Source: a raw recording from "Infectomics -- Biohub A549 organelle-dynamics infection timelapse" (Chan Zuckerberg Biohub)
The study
Live A549 human lung adenocarcinoma cells carrying fluorescent reporters were imaged in 3D over time on Mantis, a combined label-free and light-sheet microscope, under three conditions: uninfected, dengue virus (MOI 5) and Zika virus (MOI 5). 81 fields were filmed per condition, one well each.

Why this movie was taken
It is one field of the Zika well (B4), part of a collection made to follow organelle and cell dynamics during infection beside an uninfected control (B2) and dengue (B3). Nobody chose it for what it shows. Left panel: fluorescence, green = CAAX-mScarlet (plasma membrane), magenta = H2B-IFP (nucleus). Right panel: label-free phase of the same field, one plane. No channel reports which cells are infected. 11 frames, 120 min apart, from 5 h to 25 h after infection (taking the archive's 'hours post perturbation' as the first frame); 0.260 µm per pixel. Fluorescence is a projection that may not span the cells' whole depth, shown with gamma 0.7 and fixed contrast; the brightest parts can saturate. Bleaching, drift and focus are uncorrected. Fields of one well can overlap, so they are not independent replicates.

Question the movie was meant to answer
What, if anything, changes in the shape, membrane, nuclei and number of the cells between 5 and 25 h after Zika virus was added?

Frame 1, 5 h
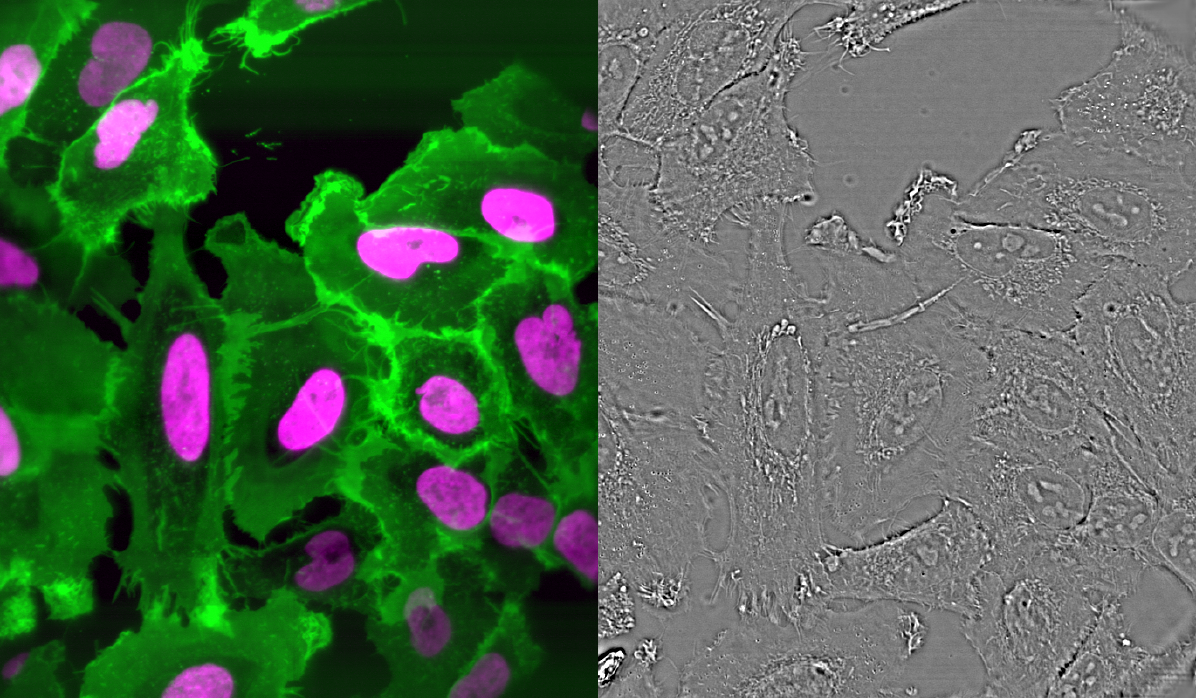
These A549 cells form a loose, still incomplete epithelial layer, and at 5 h they look like spreading, motile, living cells. CAAX-mScarlet, held in the plasma membrane by its lipid tail, outlines overlapping borders, fine spikes and folded ruffles at the edge of the cell-free gap, where actin is probably pushing the membrane outward. Short membrane strands lie in the gap, probably left on the substrate by a cell that moved or retracted. H2B-IFP marks chromatin in smooth oval or notched interphase nuclei; the dark holes in it match the dense nucleoli in phase. Its brightness differs between cells, probably through unequal reporter expression. Granular organelles crowd around the nuclei, and I see no clear mitotic figure or fragmented nucleus.

In other work, Zika enters by endocytosis, translates its RNA genome at the ER and remodels ER membranes into perinuclear replication sites; new virus, vacuoles and cell death generally come many hours later. The movie therefore asks whether that hidden takeover alters adhesion, shape, nuclei, division or survival. Five hours is early in that cycle, and nothing here identifies an infected cell. The notched nuclei and ruffles also occur in uninfected A549 cells, so this frame serves as the starting point for comparison.

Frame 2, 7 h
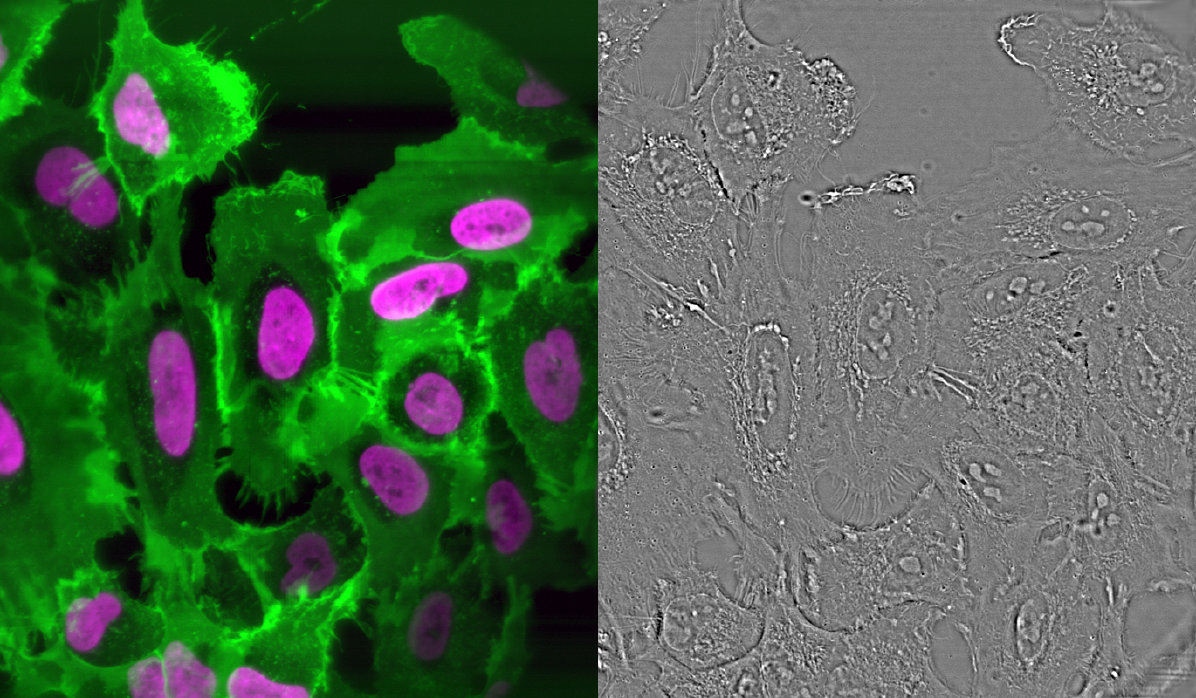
The cells are still crawling, each rebuilding its adhesions as the layer rearranges around the gap. The central cell shows a full migration cycle: it pushes a broad, ruffled lamella into the gap, its nucleus follows by about 22 µm, nearly its own length, and its rear pulls in, leaving a curved edge with a fan of retraction fibres still anchored behind it. The nuclei on either side of it shift by less than 4 µm, so this is real movement, though others nearby move about 8 to 15 µm and are clearly crawling too. Actin polymerisation probably drives the front while myosin contraction frees the rear.

The ruffled front of the notched-nucleus cell has gone, and its upper neighbour now spreads a broad, smooth lamella along the gap. Losing free edge to new contacts may have quieted its ruffling.

H2B-IFP looks dimmer across the nuclei, as it also does in uninfected fields over the same interval, so bleaching is the likelier cause than infection. Nucleoli remain distinct, and I see no mitosis or death. Nuclei entering at the lower border look like arrivals, not divisions. Vigorous motility and intact nuclei give no sign of viral damage at 7 h, though infection could be proceeding unseen.

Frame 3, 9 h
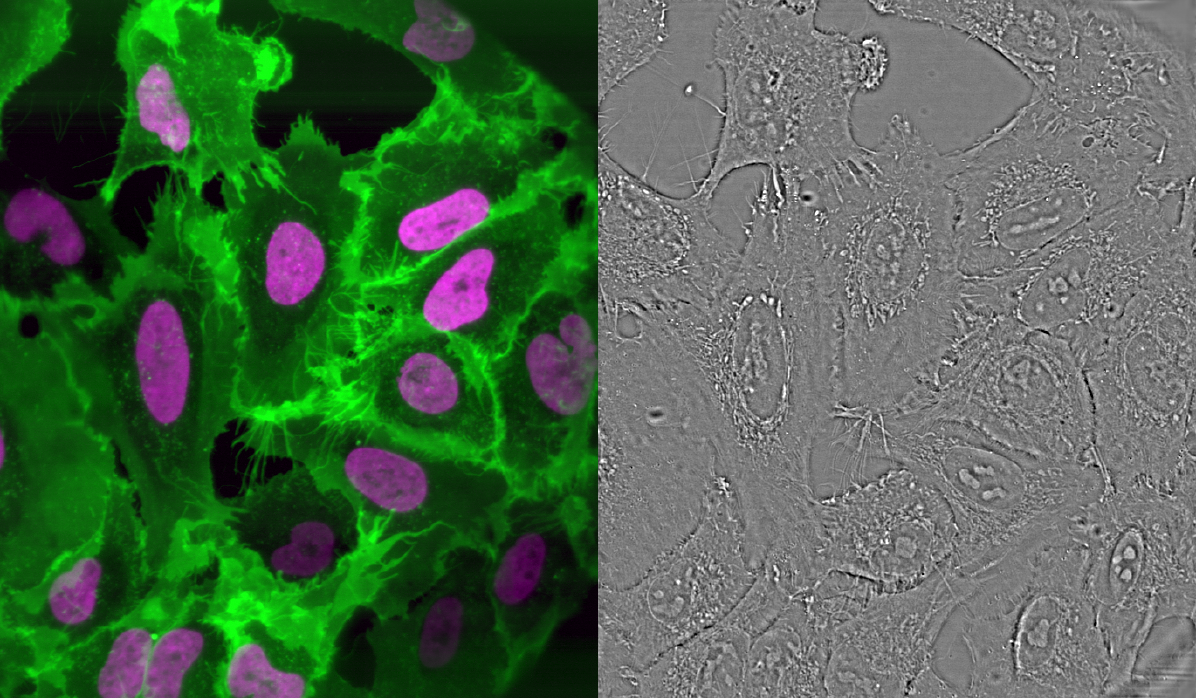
The cells are closing the gap by crawling into it and meeting across it. The central cell keeps migrating at several micrometres per hour: its front advances, its nucleus follows, and its rear pulls up to a dense, spiky edge trailing retraction fibres. Its leading ruffle has flattened into a short serrated tip where it meets the upper cell, which sends finger-like membrane processes onto it, probably to build or test a new contact.

That upper cell narrows its free-edge ruffling to one compact curl, while the cells on the right span the gap with a smooth concave margin, a shape consistent with contractile tension between anchored corners. The membrane strand left in the gap is no longer visible, perhaps swept up or engulfed.

The two bright neighbouring nuclei have rearranged, but two hours is too long to be sure which is which. I see no gain or loss of nuclei attributable to division or death, and no virus-specific change; the layer still behaves like healthy, motile epithelium.

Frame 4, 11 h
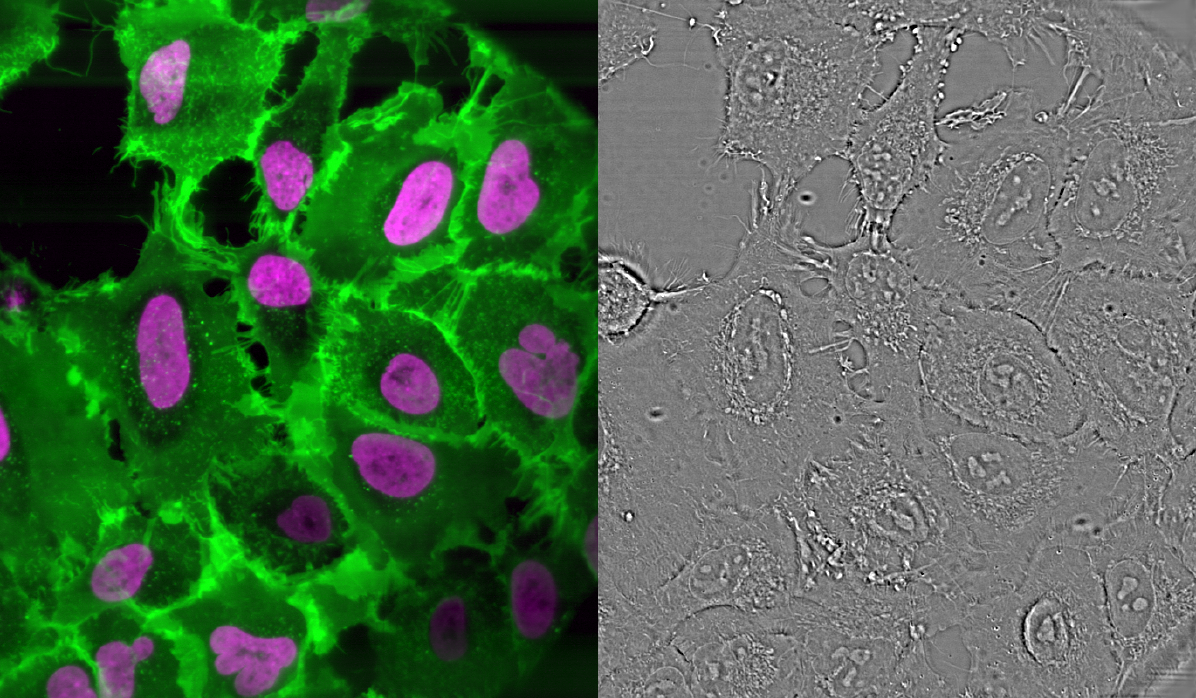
The central migrating cell has most likely divided. Where one large nucleus sat at 9 h, two smaller, similarly bright nuclei with mottled chromatin now lie one above the other, with narrow bodies joined by a membrane-rich neck. Mitosis fits within the unseen two hours, and the neighbouring nuclei can still be accounted for; a cell migrating in from above is a less likely alternative. As the pair pulled in, holes crossed by thin membrane strands opened along their borders, probably where adhesions stretched but held. If this cell was infected, the virus had not blocked its division.

The notched-nucleus cell on the left has apparently abandoned its spread area, reopening the gap I described as closing. A round, phase-dense cell tethered by a fibre now sits at the edge of the field, probably the same cell. Its H2B-IFP is faint and partly out of view, so mitotic rounding, detachment and early death all remain possible. Elsewhere, lobed nuclei remain intact, and I see no layer-wide damage.

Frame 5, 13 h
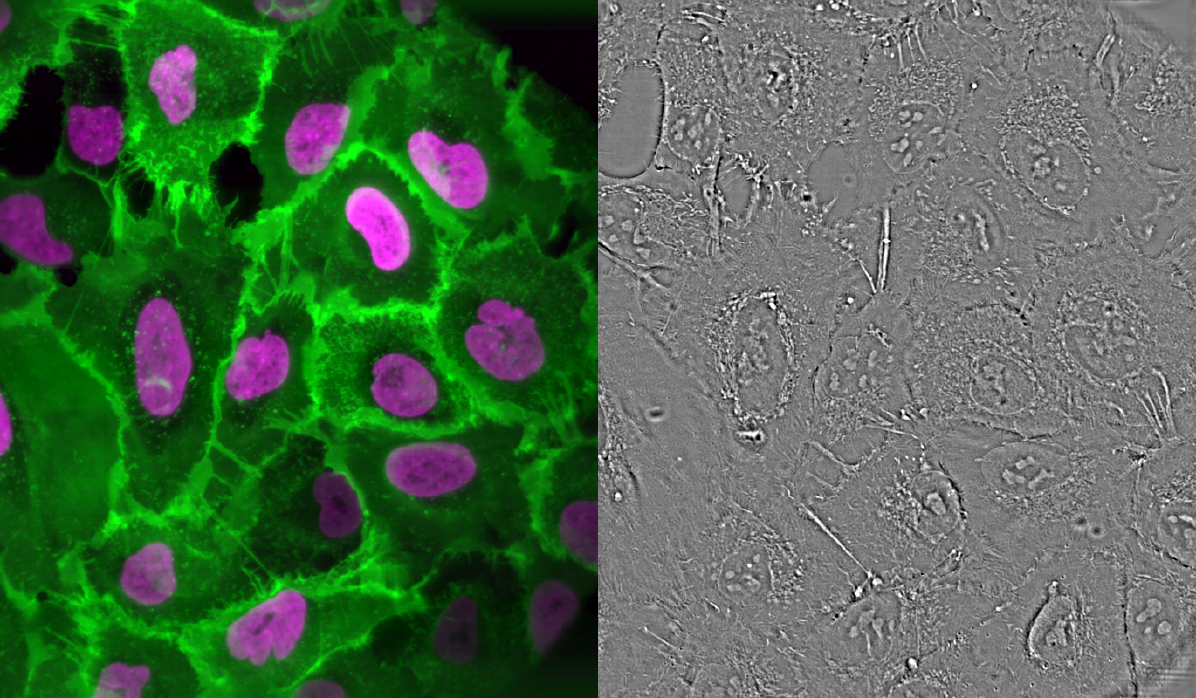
The round cell at the left edge was most likely in mitosis, not dying. Two flat cells with similar H2B-IFP brightness and intact nuclei now occupy the gap beside it, as expected if the daughters respread and rebuilt their adhesions within two hours. In an uninfected field of this experiment, a cell rounded up with a similarly small patch of H2B also became two flat cells within two hours. Here the separation was not filmed, and one cell could have migrated in. On this reading, the gap had reopened only because the mother rounded up, so the 11 h "abandoned its spread area" was temporary.

The earlier sister pair has pulled apart from about 28 to 62 µm. A bright-nucleus neighbour has moved in between them, and the membrane-rich neck is gone, leaving straight fibres that are probably remnants of stretched attachments. Both sisters have spread, show several compact nucleoli in phase, and the holes beside the lower one have sealed.

A curved CAAX band now crosses the large oval nucleus, probably a membrane fold over or into it. With two probable divisions and a closing layer, I see no Zika-induced arrest or killing by 13 h, though these cells may be uninfected.

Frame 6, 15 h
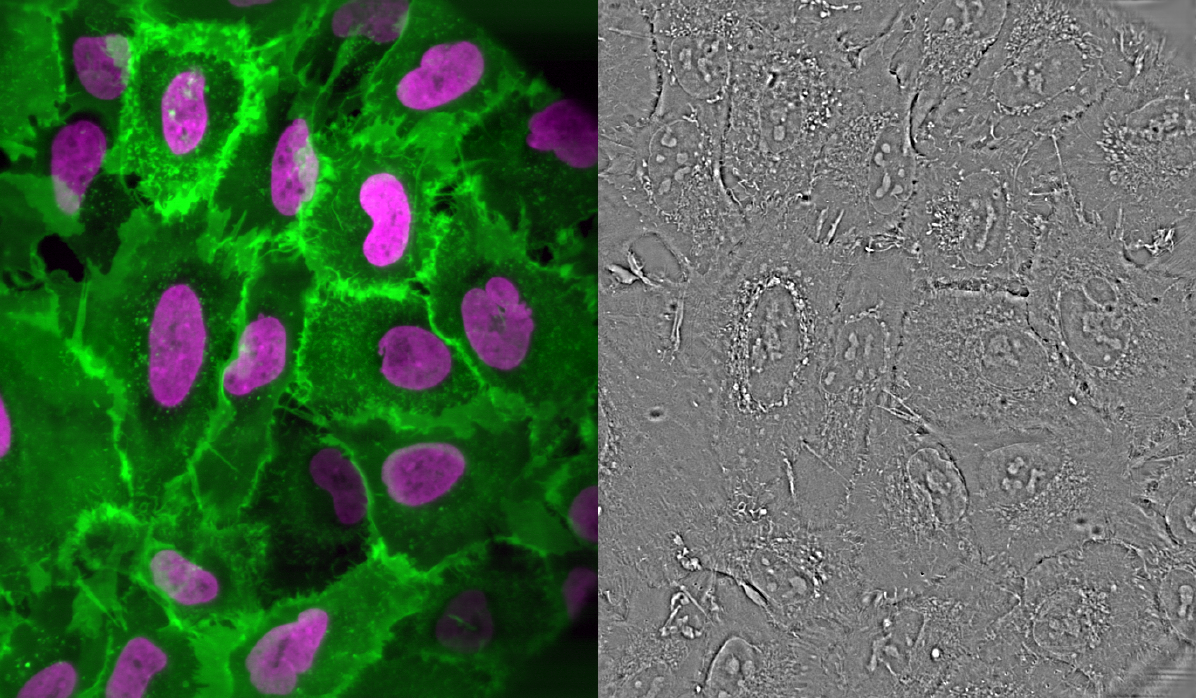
The layer closes almost all of its remaining gaps by spreading cells over and against one another. The large opening on the left has shrunk to one small hole, and the hole below the upper spiky cell has sealed, with membrane sheets now in its place. Sharp-edged CAAX-mScarlet patches covering parts of several nuclei suggest that neighbouring lamellae slide over or under cell bodies before the contacts settle.

The presumed sisters have stopped separating: their nuclei are now about 50 µm apart instead of 62, and the straight fibres between them are gone, released or reabsorbed. The CAAX band across the large oval nucleus has vanished while the nucleus stays smooth, favouring a temporary membrane fold over lasting nuclear damage.

Phase-bright granules crowd more tightly around that nucleus. They may be lysosomes or lipid droplets, but a looser ring was already present at 13 h, so I cannot attribute them to Zika replication. Extra nuclei at the edges look like arrivals; I see no mitosis, fragmentation or killing.

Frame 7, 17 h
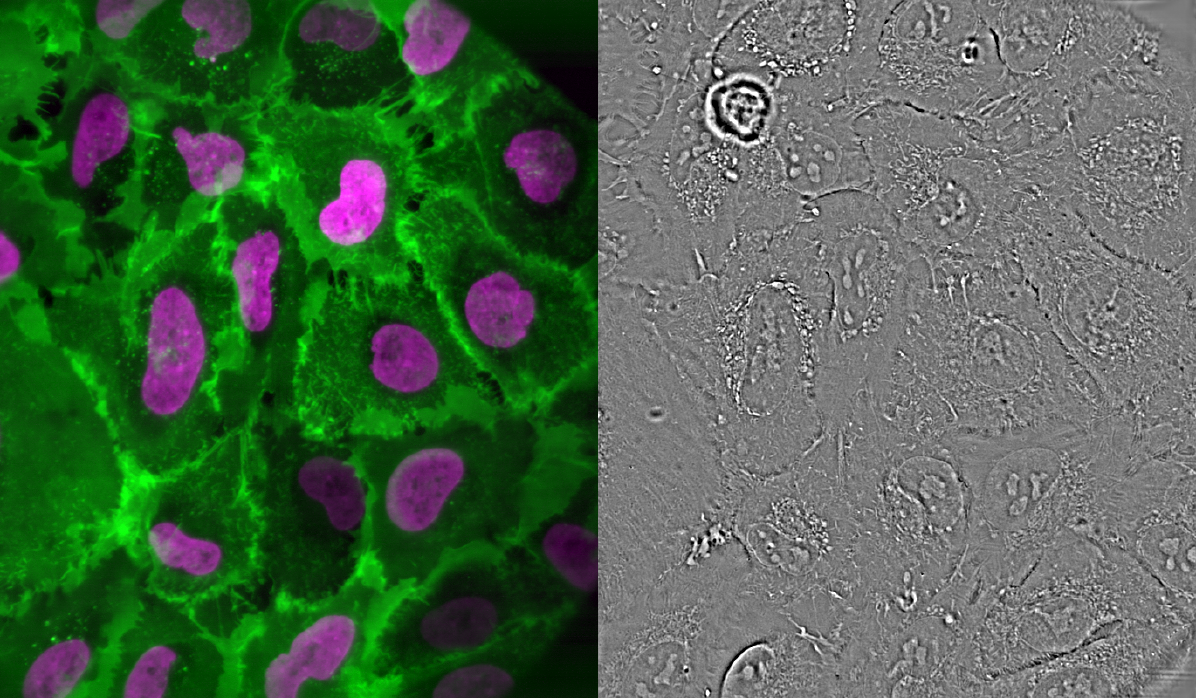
The layer has probably lost its first cell, while the others shift past one another and crowding bends their nuclei. A round, strongly refractile body about 18 µm across now sits where the spiky, CAAX-rich cell lay at 15 h, and that cell's bright, rough membrane is gone. Two hours ago three bright nuclei occupied this part of the layer, the spiky cell's and the two sisters'; only two remain here, and no bright nucleus has appeared elsewhere to replace the third. One cell, most likely the spiky one, has probably rounded up and let go of the substrate. The body has no clear H2B-IFP, perhaps because it stands above the fluorescence projection; a mitotic cell would be expected to show condensed chromatin, so detachment and death are more likely. Nothing links this loss to Zika rather than ordinary turnover.

The last sizeable hole on the left has closed. The straight, ruffled border below the bright-nucleus cell has broken up into fine spikes and small slits, as expected if that contact is being remodelled. The nucleus beside the large oval one is now longer and narrower, the oval one has bent, and a nucleus above them carries a blunt nose several micrometres long. Its chromatin is unfragmented, so squeezing during movement is more likely than apoptosis, though a local weakness in the lamina could also form such a nose.

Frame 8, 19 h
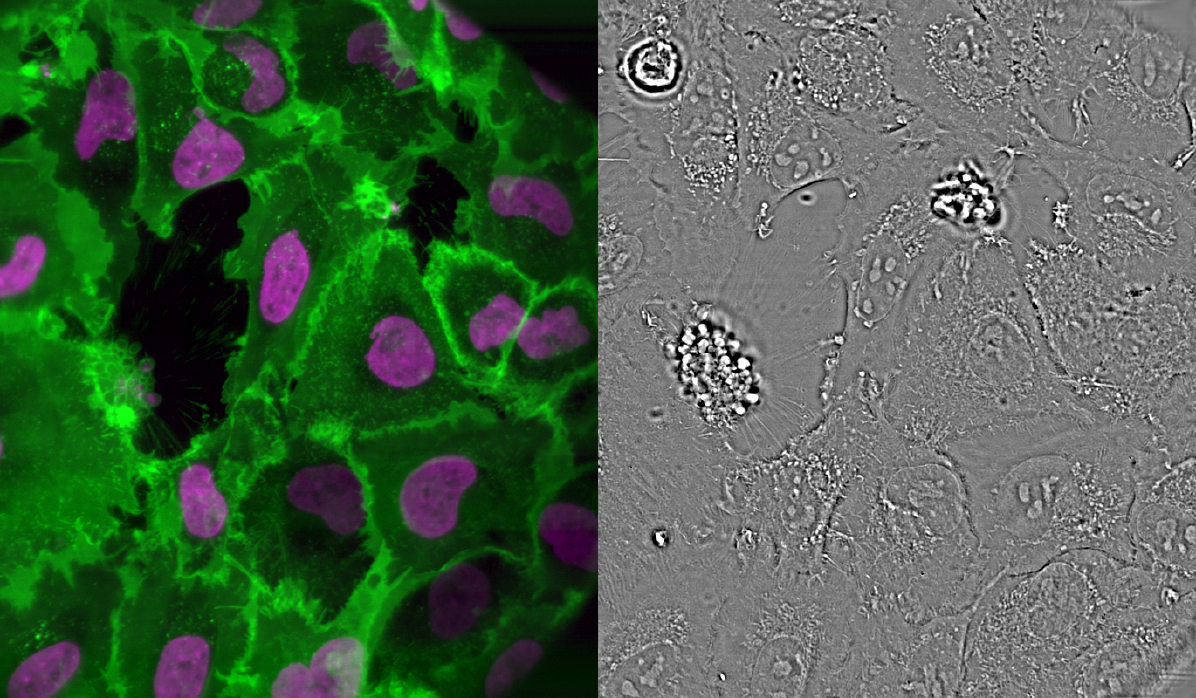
Two more cells have died within two hours, most likely by apoptosis, the clearest deaths so far. The large oval nucleus has vanished, and beside its former position a shrunken cell has broken into a cluster of CAAX-lined blebs, a few containing H2B-IFP fragments. The bright-nucleus cell is likewise gone, leaving a compact, phase-dense remnant with a speck of H2B. In apoptosis, caspases activate ROCK1, actomyosin contraction drives blebbing, and chromatin is fragmented. The contracting cells pulled off their neighbours, opening holes of about 1,360 and 210 µm² still streaked with adherent membrane fibres.

Zika could be responsible, and the oval cell was the one crowded with granules at 15 h, but ordinary apoptosis fits equally well. The refractile body has shifted about 25 µm and now has specks of H2B-IFP and bright CAAX membrane within its outline, which supports a detached dead cell.

The nuclear nose persists, now narrow-necked, favouring a herniation over brief squeezing. On the right, two smaller nuclei separated by a membrane replace one, probably a division, though a neighbour may have arrived. Most other cells remain spread and intact.

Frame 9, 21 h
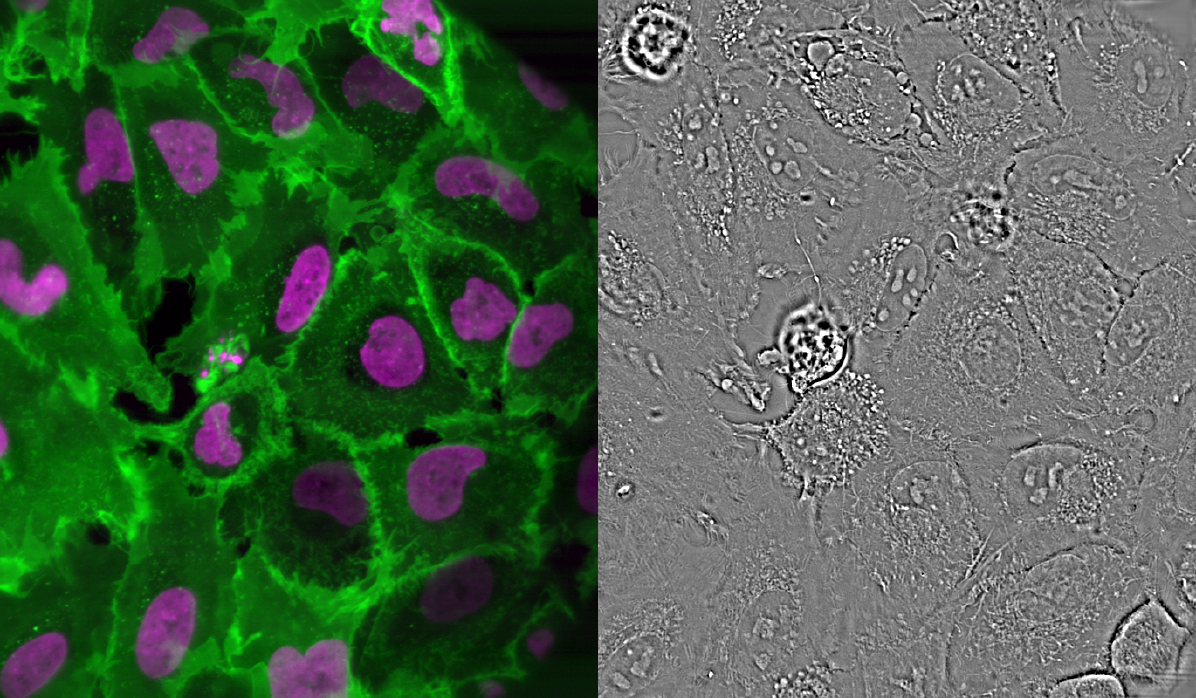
The surviving cells are repairing the layer around the dead ones. Neighbouring lamellae with serrated edges have crawled across both death holes, nearly closing the smaller and cutting the larger from about 1,360 to 230 µm², split into a few openings. The blebbed corpse has moved about 25 µm, probably carried or pulled by its neighbours, and packed down. Its H2B-IFP is now a cluster of bright, condensed beads, which strengthens the case for apoptosis. The second remnant has lost its visible H2B speck and looks flatter in phase; it may be out of focus or partly engulfed.

The cell touching the corpse has drawn into a compact, granular, spiky-edged body around an indented but unfragmented nucleus, which covers about a fifth less area than at 19 h, through contraction, clearance or early distress. An upper cell has several large, clear vacuoles; Zika is known to cause vacuolation elsewhere (PMC6971992), but macropinocytosis or stress could too.

The nuclear nose is gone, so I overstated a lasting herniation. Two sharp-edged cells with small nuclei at the lower corner are probably new daughters, suggesting that division continues.

